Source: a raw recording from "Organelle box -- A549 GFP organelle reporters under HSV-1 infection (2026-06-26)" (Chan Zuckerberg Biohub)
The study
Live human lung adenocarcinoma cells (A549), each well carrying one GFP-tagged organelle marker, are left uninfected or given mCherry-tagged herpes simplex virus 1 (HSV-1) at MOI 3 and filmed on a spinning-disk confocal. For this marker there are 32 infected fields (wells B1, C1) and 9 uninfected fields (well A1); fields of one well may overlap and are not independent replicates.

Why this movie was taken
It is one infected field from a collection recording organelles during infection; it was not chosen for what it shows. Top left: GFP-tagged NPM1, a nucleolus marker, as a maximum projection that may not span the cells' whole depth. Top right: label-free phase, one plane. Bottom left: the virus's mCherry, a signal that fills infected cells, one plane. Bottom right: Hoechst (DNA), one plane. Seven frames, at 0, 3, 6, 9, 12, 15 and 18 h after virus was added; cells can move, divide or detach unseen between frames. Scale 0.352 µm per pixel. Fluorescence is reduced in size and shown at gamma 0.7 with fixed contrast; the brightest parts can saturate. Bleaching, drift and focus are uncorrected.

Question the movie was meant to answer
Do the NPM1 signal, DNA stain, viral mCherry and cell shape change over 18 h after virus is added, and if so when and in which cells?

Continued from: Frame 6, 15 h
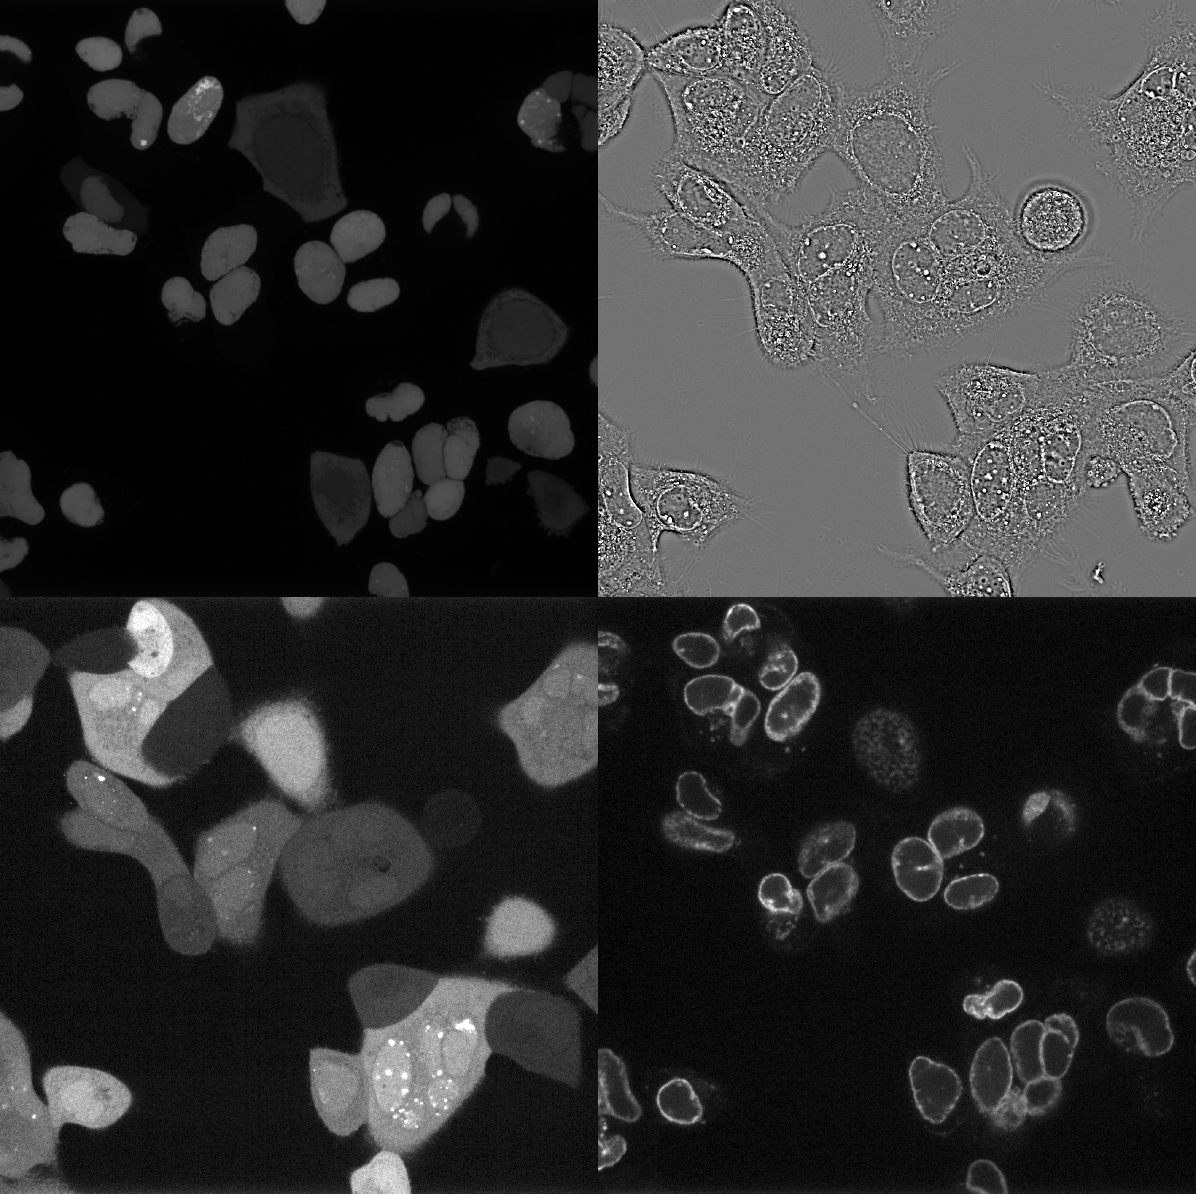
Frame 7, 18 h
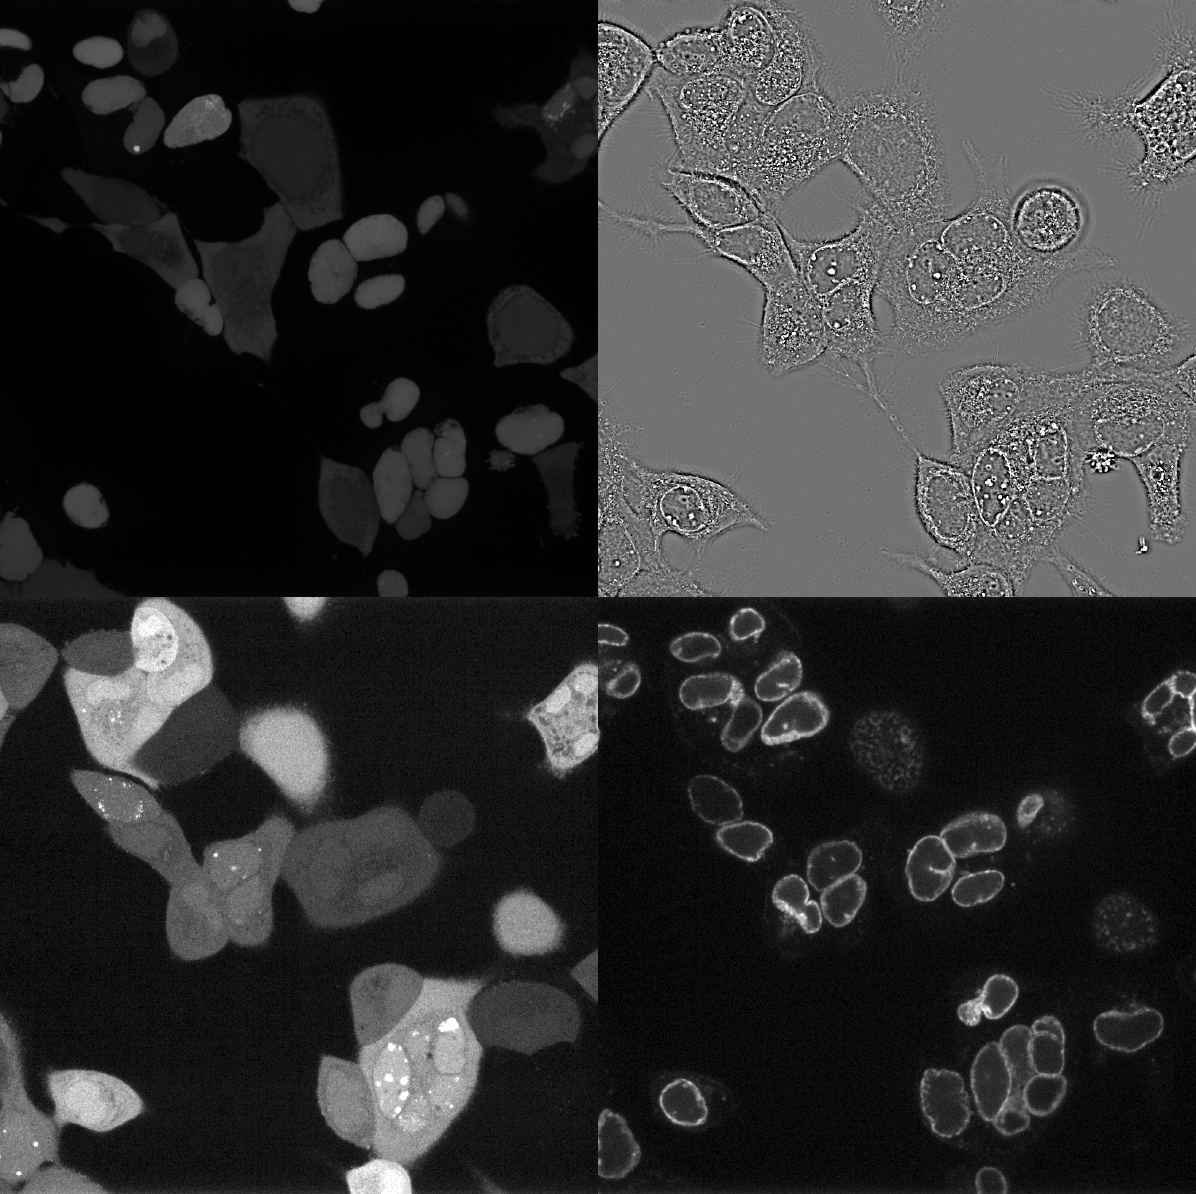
Nuclear NPM1 retention has now failed in a second wave of cells, so roughly half the field is passing from nucleolar dispersal to whole-cell release. The cytoplasm of the cell with two nuclei just left of the large central cell, barely labelled with NPM1 at 15 h, has filled and is now slightly brighter than the nuclei; that of both cells in the left-hand pair is now filled. A bright rounded cell at the top of the upper-left cluster has also begun to release NPM1. Hoechst still outlines their nuclei, so altered transport or a permeable envelope is likelier than nuclear collapse. The bottom multinucleate cell and the faint-mCherry central cell still retain NPM1.

The right-edge multinucleate cell has contracted onto retraction fibres while its cytoplasm gained NPM1 and vacuole-like gaps in brighter mCherry, probably advanced cytopathic damage. The compact upper-left cell has lost its large NPM1 clusters, leaving scattered ones, while its mCherry is still faint, again showing remodelling before strong reporter expression.

The mCherry puncta in the bottom multinucleate cell and the upper cell of the left-hand pair lie mostly within nuclear outlines, favouring nuclear viral assemblies, though one plane cannot exclude envelope folds. In the fused upper-left cell some puncta lie between nuclei, so not every punctum need be the same structure.

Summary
NPM1 is held in the nucleolus by ribosomal RNA and protein partners, in exchange with a nucleoplasmic pool; HSV-1 transcribes and replicates in the same nuclei. The field started (0 h) with mostly bright, lobed nucleoli and no detectable mCherry, but a few nuclei were already NPM1-diffuse. By 3 h many nucleoli had loosened, far more than in uninfected fields. At 6 h a few cells became faintly mCherry-positive, and the elongated cell combined NPM1 dispersal with Hoechst at the nuclear rim. By 9 h most cells were mCherry-positive and several nuclei hollow, as expected if replication compartments press chromatin outward (PMC6832731), a link this movie cannot prove. From 12 h NPM1 reached the cytoplasm, in two cells first, then in about half the field by 18 h, usually with the Hoechst outline intact. Altered transport or a permeable envelope probably explains this. Cells also retracted, leaving gaps; some neighbours probably fused between 9 and 15 h, and one right-edge multinucleate cell contracted by 18 h. Timing varied widely between neighbours.

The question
All four readouts change. NPM1 loosens from 3 h, is nearly uniform in about three quarters of nuclei by 12 h, and enters the cytoplasm of a growing subset from 12 h. mCherry is clear in about a fifth of nuclei at 6 h, 60% at 9 h and 90% at 12 h, and brightens through 18 h. Rim-weighted Hoechst reaches nearly half of nuclei by 6 h and about four fifths by 15 h, though focus affects this measure. Retraction is clear from 6 h. In three uninfected fields nucleoli stay bright, rim-weighted nuclei stay below about a sixth and mCherry stays at background for 18 h, and two other infected fields, one in another well, repeat the sequence; the changes therefore go with infection. Cell by cell in this field, neither NPM1 dispersal nor hollowing follows mCherry level closely. Three-hour gaps leave exact order open, and no viral factor is identified.

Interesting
1. NPM1 release does not follow mCherry level: the bottom multinucleate cell keeps nuclear NPM1 to 18 h, while dimmer cells release it. Envelope permeability or transport may have its own trigger. The observation is firm, the cause unknown. A dim, mCherry-dark cell at lower right had NPM1 throughout at 0 h, and a few uninfected cells also have cytoplasmic NPM1, so its presence is not infection-specific. Test with a nuclear import reporter, lamin imaging and a death dye.

2. Cells probably fuse selectively. An mCherry-dark cell and its faint neighbour become one evenly filled, three-nucleus cell by 12 h, and an upper-left mCherry border vanishes by 15 h, while the adjacent compact cell stays separate to 18 h. Moderate confidence. Test with a membrane dye, mixed cytoplasmic labels and a fusion-blocking antibody.

3. The two large cells with early release show dim, rimless Hoechst from 6 h. An off-focus plane is at least as likely as a distinct chromatin state. Test with Hoechst z-stacks.

4. mCherry puncta in the bottom multinucleate cell are visible at 6 h and become larger and brighter within nuclear outlines. They may be viral assemblies; moderate confidence in location, low in identity. Test by staining capsid and ICP8 in z-stacks, with and without a viral polymerase inhibitor.

